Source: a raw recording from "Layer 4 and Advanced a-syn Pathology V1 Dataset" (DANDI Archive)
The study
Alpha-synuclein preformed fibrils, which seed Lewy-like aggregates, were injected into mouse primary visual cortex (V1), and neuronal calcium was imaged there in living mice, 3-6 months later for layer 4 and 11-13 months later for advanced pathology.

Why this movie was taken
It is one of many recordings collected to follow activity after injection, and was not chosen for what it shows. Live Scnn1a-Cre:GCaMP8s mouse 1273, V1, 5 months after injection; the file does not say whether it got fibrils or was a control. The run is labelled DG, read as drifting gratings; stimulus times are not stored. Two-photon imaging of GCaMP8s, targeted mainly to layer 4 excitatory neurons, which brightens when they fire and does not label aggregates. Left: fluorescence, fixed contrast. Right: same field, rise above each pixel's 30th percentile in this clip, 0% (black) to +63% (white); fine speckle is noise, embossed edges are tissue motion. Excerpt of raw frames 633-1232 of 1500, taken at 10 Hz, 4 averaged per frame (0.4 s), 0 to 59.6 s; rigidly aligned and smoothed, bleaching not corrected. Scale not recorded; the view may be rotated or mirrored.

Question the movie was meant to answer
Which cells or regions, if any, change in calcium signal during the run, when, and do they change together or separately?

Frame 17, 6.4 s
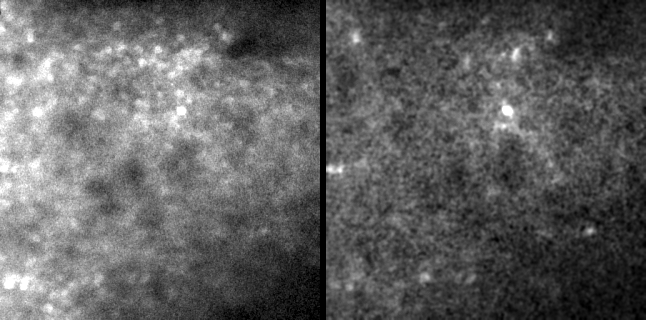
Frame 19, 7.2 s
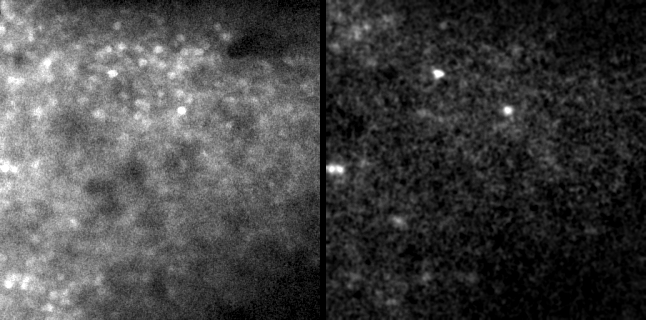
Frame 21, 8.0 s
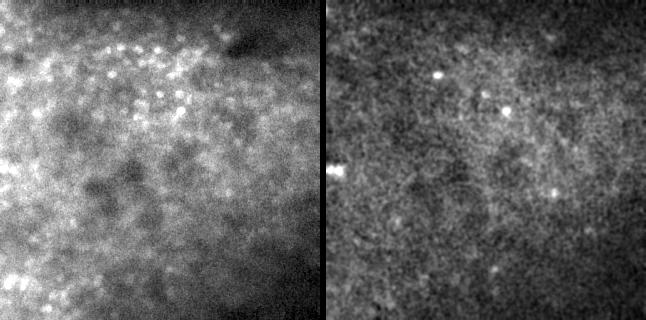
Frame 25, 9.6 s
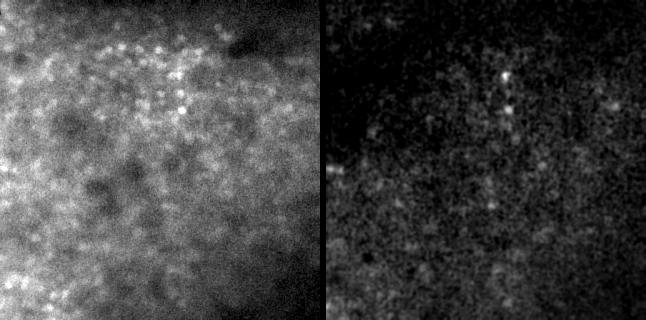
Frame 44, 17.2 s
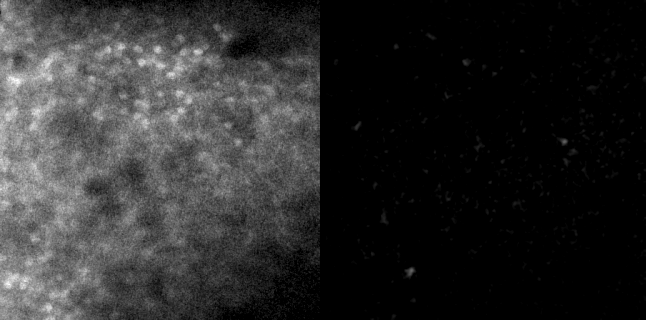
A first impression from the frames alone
Shared rises recur roughly every 4 s, a regularity the notes missed. Seen: from the notes and sheets, rises fall near 13.6, 18.0, 22.0, 25.6-26.4, 30.0, 34.0, 38.0, 42.0, 46.4, 50.0, 54.4 and 58.4 s. Folded at 4 s, displayed frames at 6.4, 18.4, 22.0, 22.4, 26.4, 30.4, 34.0, 42.4, 46.4, 50.0 and 54.4 s are all raised (10.0 s is dark), while 4.8, 16.8, 28.8, 36.8, 40.8 and 52.8 s are all dim or silent. Extra rises at 8.0-8.4 and 52.0-52.4 s do not fit. Inference: this could be a hidden grating or blank cycle driving neuropil, which would give the missing stimulus times. A slow network or arousal rhythm, or a periodic gain or movement artefact, could look the same. The period was found after the fact from a selection of frames.

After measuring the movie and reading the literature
A hidden four-second beat, probably the visual stimulus
The faint field-wide glow in this mouse visual cortex contains a 4-second rhythm that is also detectable in five of the six recordings tested one by one, and in all six pooled, so it is most likely the repeat cycle of the moving-stripe stimulus whose timing was not stored.

Two tests that would settle the cause, a dark run and stored stimulus times, were not available. What follows shows a shared 4 s clock and infers that it is the grating cycle.

Visual cortex glows not only from cell bodies but from the mesh of dendrites and axons between them. In this clip that shared glow fluctuates by about 7% (SD), and the first reader suspected a 4 s beat.

The beat is there. The spectrum peaks at 0.25 Hz with harmonics at 0.5 and 0.75 Hz; a 4 s fold explains 20% of variance (p=0.003), while 3.6 and 4.4 s are null. The reader's version is too tidy: maxima are irregular, 3 of 15 cycles run against the pattern, a 2 s fold is stronger here, and most variance is something else.

The period was chosen after looking at this clip, so other recordings decide. Individually, 4 of 5 further grating runs show it; m1303 does not. Pooled over the five, 0.25 Hz is the top frequency (p=0.00005), and also in the three other mice alone (p=0.00055). Frame averaging could alias breathing into this band, but breathing would hardly match across mice (inference).

Which clock? Light leaking from the screen should add equally everywhere, yet the rise scales with brightness (r 0.84-0.96). A cycling laser gain would scale too. I therefore removed from each frame any additive and brightness-dependent change. Over six runs 0.25 Hz was still the top bin in the local remainder (p=0.00005), and a planted uniform gain did not survive this step while a planted patterned signal did. In the main clip alone that remainder ranks only fifth, and in m1303 seventh, so gain could contribute there. Shifts explain little overall, but runs 182 and 131 have motion at this frequency, perhaps stimulus-linked.

I favour a 4 s stimulus cycle driving layer 4 neuropil, about 85%. Against a simple picture, soma events are not significantly locked in any of six movies, and neuropil-subtracted somata show only a small excess. Sparse tuned cells could behave so (inference), but I could not recover direction order. The 2 s harmonic occurs in 1 of 6 runs; its cause is untested.

The record gives no stimulus timing and searches found no paper. The nearest opened paper, PMC5519560, already shows strong, reliable grating-driven neuropil with less reliable somata in mouse V1; PMC6971207 reports layer 4 neuropil driven by gratings in Scnn1a-Cre mice. What is left is practical: a likely 4.0 s stimulus period for this deposit. It says nothing about synuclein.

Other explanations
1. Laser-power or gain cycling alone (about 4%): gives field-mean peak, but uniform gain cannot make the local residual. It could still contribute to the field mean, particularly in the main clip and m1303, where the residual is weak. 
2. Screen light leak alone (about 2%): predicts an equal additive rise everywhere. Rise scales with brightness (r 0.84-0.96; darkest main blocks at 0.48 of mean brightness rise 0.40 of mean) and the residual removes additive terms. In 152 an additive part (intercept 0.39) is possible. 
3. Tissue motion or focus linked to the stimulus (about 4%): could be spatially patterned. Shifts explain little in most runs, but dx in 182 (SNR 14.5) and dy in 131 (SNR 10.9) have 0.25 Hz power, and 182's fold falls from 0.30 to 0.19 after xy plus image correlation. 
4. Endogenous arousal or slow rhythm, or breathing aliased by frame averaging (about 4%): would need almost the same frequency in different mice. May explain the other 70-80% of variance and the 0.583 Hz peak in 152. 
5. Chance or post hoc choice (under 1%): rejected by other mice alone.

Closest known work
Nearest: PMC5519560 (opened at passages): two-photon OGB/GCaMP6s neuropil in mouse V1 layer 2/3 responds strongly to drifting gratings and more reliably than nearby somata. Same: shared grating-driven neuropil, less reliable somata. Differs: layer 2/3, known 0.5-0.6 s stimuli with 1.5 s gaps, no synuclein. Left as new: only the 4.0 s period of this deposit. 
PMC6971207 (opened at passages): Scnn1a-Cre layer 4 V1, one-photon endoscope; neuropil and somatic responses to phase-reversing gratings differ; drifting gratings at 3 s on, 5 s off. Differs: method, plasticity question, timing known. 
PMC8643497 (opened at passages): PFF mice, S1 layer 2/3, hyperactivity and increased synchrony. Differs: area, layer, striatal injection, no gratings. 
PMC11507930 (opened at passages): in vivo imaging of synuclein inclusions; no visual calcium response in the passages returned. 
PMC13175198 (not opened; search result openings only): intrastriatal PFF mice, pattern visual evoked potentials and retina.

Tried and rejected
Soma-event phase locking: not significant in 6 of 6 movies; pooled events aligned to the field peak nearly flat apart from one bin at 13.2% against 10% expected. Stimulus-sequence repeat by population-vector lag correlation: no clear repeat peaks up to 52 s. Epoch boundaries from population change rate: SNR above 5 in 1 of 6 only. Common phase relative to raw frame 0: none, but six runs is few. The split-half map reliability (r 0.56-0.87 raw, 0.57-0.83 after brightness regression) is not specific to the 4 s signal, since ongoing local fluctuations also project onto it; it was replaced by the gain-removed test with planted controls. Uniform gain, additive leak and saturation as sole explanations: rejected for the pooled runs. First registration attempt failed on a library argument, rerun in a check.

